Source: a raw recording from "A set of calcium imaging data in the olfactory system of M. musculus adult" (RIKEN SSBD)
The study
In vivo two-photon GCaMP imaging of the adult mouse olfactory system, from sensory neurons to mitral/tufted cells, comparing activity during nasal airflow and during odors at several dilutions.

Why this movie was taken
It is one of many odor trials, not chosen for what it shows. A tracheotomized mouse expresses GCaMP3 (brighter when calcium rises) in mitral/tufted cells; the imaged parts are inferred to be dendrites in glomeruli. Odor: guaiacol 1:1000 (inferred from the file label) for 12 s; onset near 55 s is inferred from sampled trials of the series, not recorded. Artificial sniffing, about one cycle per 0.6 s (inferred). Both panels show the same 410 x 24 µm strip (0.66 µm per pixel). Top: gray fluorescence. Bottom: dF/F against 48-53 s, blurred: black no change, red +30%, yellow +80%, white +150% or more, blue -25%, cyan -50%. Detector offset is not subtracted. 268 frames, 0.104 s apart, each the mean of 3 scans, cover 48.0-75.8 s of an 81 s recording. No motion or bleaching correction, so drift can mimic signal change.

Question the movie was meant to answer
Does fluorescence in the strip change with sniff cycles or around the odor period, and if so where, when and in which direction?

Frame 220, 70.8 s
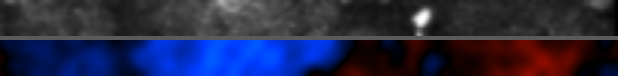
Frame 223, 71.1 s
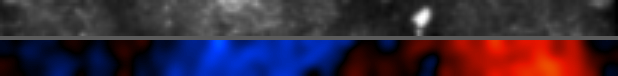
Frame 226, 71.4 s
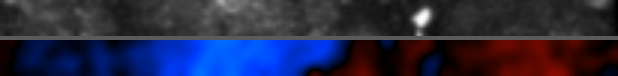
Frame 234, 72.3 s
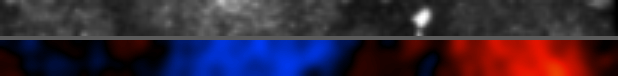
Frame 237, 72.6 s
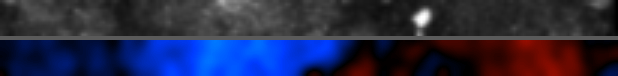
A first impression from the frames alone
After the odor, the core loses both resting calcium and over half its airflow pulse, and the loss starts with a delay. The frames show the core still near baseline at 67.9-68.6 s, just after the odor-driven regions fall silent. It then drops to about 25% below by 70.8 s and stays low to the end, more than eight seconds after the inferred odor end. The flank and patch fall far less. Sensory-neuron adaptation built up during odor should be greatest at odor end, so the one to two second delay needs explaining. Inference: fading odor excitation may unmask adaptation that is already there, or inhibition may build up after offset, through presynaptic GABA-B action or short-axon cells recruited by neighboring glomeruli. Established elsewhere: suppressed mitral/tufted calcium usually goes with reduced glutamate (PMC8059884). The same trials reportedly repeat the drop (16-20%).

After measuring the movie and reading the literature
Sniff pulses fade seconds after an odor ends
In one small region of one mouse's olfactory bulb, in 4 of 4 trials, the calcium pulse driven by each artificial sniff was still about full-sized on the first sniff after a 12-second odor, then shrank over the next several sniffs to about a quarter to two fifths of its pre-odor size while average calcium fell 17-30% below its pre-odor level.

The cause is untested: no blank trial, flow or odor trace, sensory-terminal signal or inhibition block is available. All four trials share one animal, field, odor and dilution.

What is seen, in 4 of 4 trials, concerns one broad region that pulses with each 0.6 s artificial sniff before odor. Guaiacol excites it and its neighbors. At odor end the left and right neighbors half-fall within 0.1 s of onset + 12 s. The core stays near its pre-odor level for about a second, then falls to -17 to -30%, with half-fall 1.4-1.8 s after odor end. Sham offsets before odor give no such fall; sham offsets in mid-odor give -10 to -20% against -24 to -32% at the true offset.

The first sniff after odor evokes 93-117% of the pre-odor core pulse, the second 53-83%, and by 3-6 s 24-40% remains. The first exceeds all of the last five odor sniffs in 11 of 12 region-trials, in raw frames and without gamma correction; simulated frame averaging cannot produce this. Drift is about 0.3 um and the landmark does not dim.

The first reader was right about fall, pulse loss and delay. One contrast is softer than stated: the flank's mean falls nearly as much as the right core's in three of four trials, though it keeps 54-65% of its pulse. The right region stays above baseline and gains a sniff pulse. Pulse and mean decline together, so I infer that the 'resting' loss is mostly lost sniff-driven calcium.

Against my reading: only one sniff per trial is fully intact; the core had already sagged and its pulse had already shrunk during odor, so some adaptation preceded offset; lingering odor could sustain a more sensitive region; and the right region's new pulse might itself be lingering odor. I put suppression developing after offset at about 45%, unmasked adaptation at 35%, a valve-linked flow change at 12%. GABA-B or short-axon cells remain untested.

The nearest opened paper, PMC13066794, already shows seconds-long suppression of odor-excited mouse glomeruli after odor; PMC4585128 shows minutes-long habituation of peripheral origin. What remains, not found in the passages read, is the sniff-by-sniff loss of the airflow pulse after a nearly intact first sniff. The probable source paper (Iwata et al. 2017) could not be opened and may plot these trials. Blank-valve trials with terminal or glutamate imaging would decide.

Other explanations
1. Adaptation already present, unmasked as residual odor clears from a more sensitive region (about 35%). For: in-odor sag (shams -10 to -20%) and reduced late-odor pulse; peripheral adaptation explains M/T habituation in PMC4585128; the right region's new pulse may be lingering odor. Against: left and right regions go quiet within one sniff. Not excluded.
2. Flow, humidity or pressure change at valve switching (about 12%). For: no flow trace, no blank. Against: right-region pulse grows while core pulse shrinks; flank and core lose different fractions. A uniform flow drop does not suffice, but a region-specific effect is possible.
3. Drift, focus, bleaching or display scaling (about 3%). Against: checks. For: core baseline declines across trials (coreL about 100, 90, 86 in trials 11, 13, 15), from bleaching or incomplete recovery.
4. Indicator decay alone (under 5%): left tau about 0.3 s, assuming similar kinetics in the core.
5. Lateral GABAergic inhibition, as one form of the preferred cause (about 15%): the core falls while the right-region pulse re-emerges, a coincidence in time only. Against: the core keeps 70-90% of its pulse during odor, when both neighbors are most active; PMC8059884 found suppressed MT calcium nearly always with suppressed glutamate.

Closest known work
Nearest: PMC13066794 (opened in part). Mouse M/T dendrite glomeruli (GCaMP6f) and locust neurons; OFF responses are anticorrelated with ON responses, with suppression of ON-responding glomeruli lasting seconds. Same: seconds-long post-odor suppression of odor-excited glomeruli. Left as new, in the passages read: sniff-by-sniff loss of an airflow-locked pulse, about intact on the first post-odor sniff.
PMC4585128 (opened in part): M/T glomerular odor responses reduced for minutes after 30 s odor, attributed to peripheral adaptation. Differs: tests odor pulses a minute or more later, not airflow responses in the first seconds.
PMC8059884 (opened in part): suppressed MT calcium usually accompanies reduced glutamate; suppression scored only to 0.5 s after offset.
PMC13116878 (opened in part): basal glomerular activity depends partly on airflow and differs by glomerulus; no post-odor seconds-scale dynamics in the passages read.
PMC6397952, PMC3578271, PMC7378796: not opened, search abstracts only; OFF-type responses, juxtaglomerular offset responses, sniff-locking.

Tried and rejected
Rejected: drift, saturation or landmark fading; indicator decay alone; gamma inversion, spline interpolation or 3-scan averaging as the source of the intact first sniff; uniform airflow loss (right-region pulse rises). Weakened: 'plain continuation of the in-odor sag' is disfavored by the late-odor slope, but mid-odor shams of -10 to -20% show that the sag is substantial. Correlation of drop with pulse loss is partly shared brightness (drop vs F0 r -0.91 to -0.96 in three printed trials), so fractional and partial values are used. Not decided: phase shifts of tens of milliseconds at 0.104 s frames; whether core and flank are one glomerulus. Printed output of checks was cut before the last movie or movies; checks cover all four.

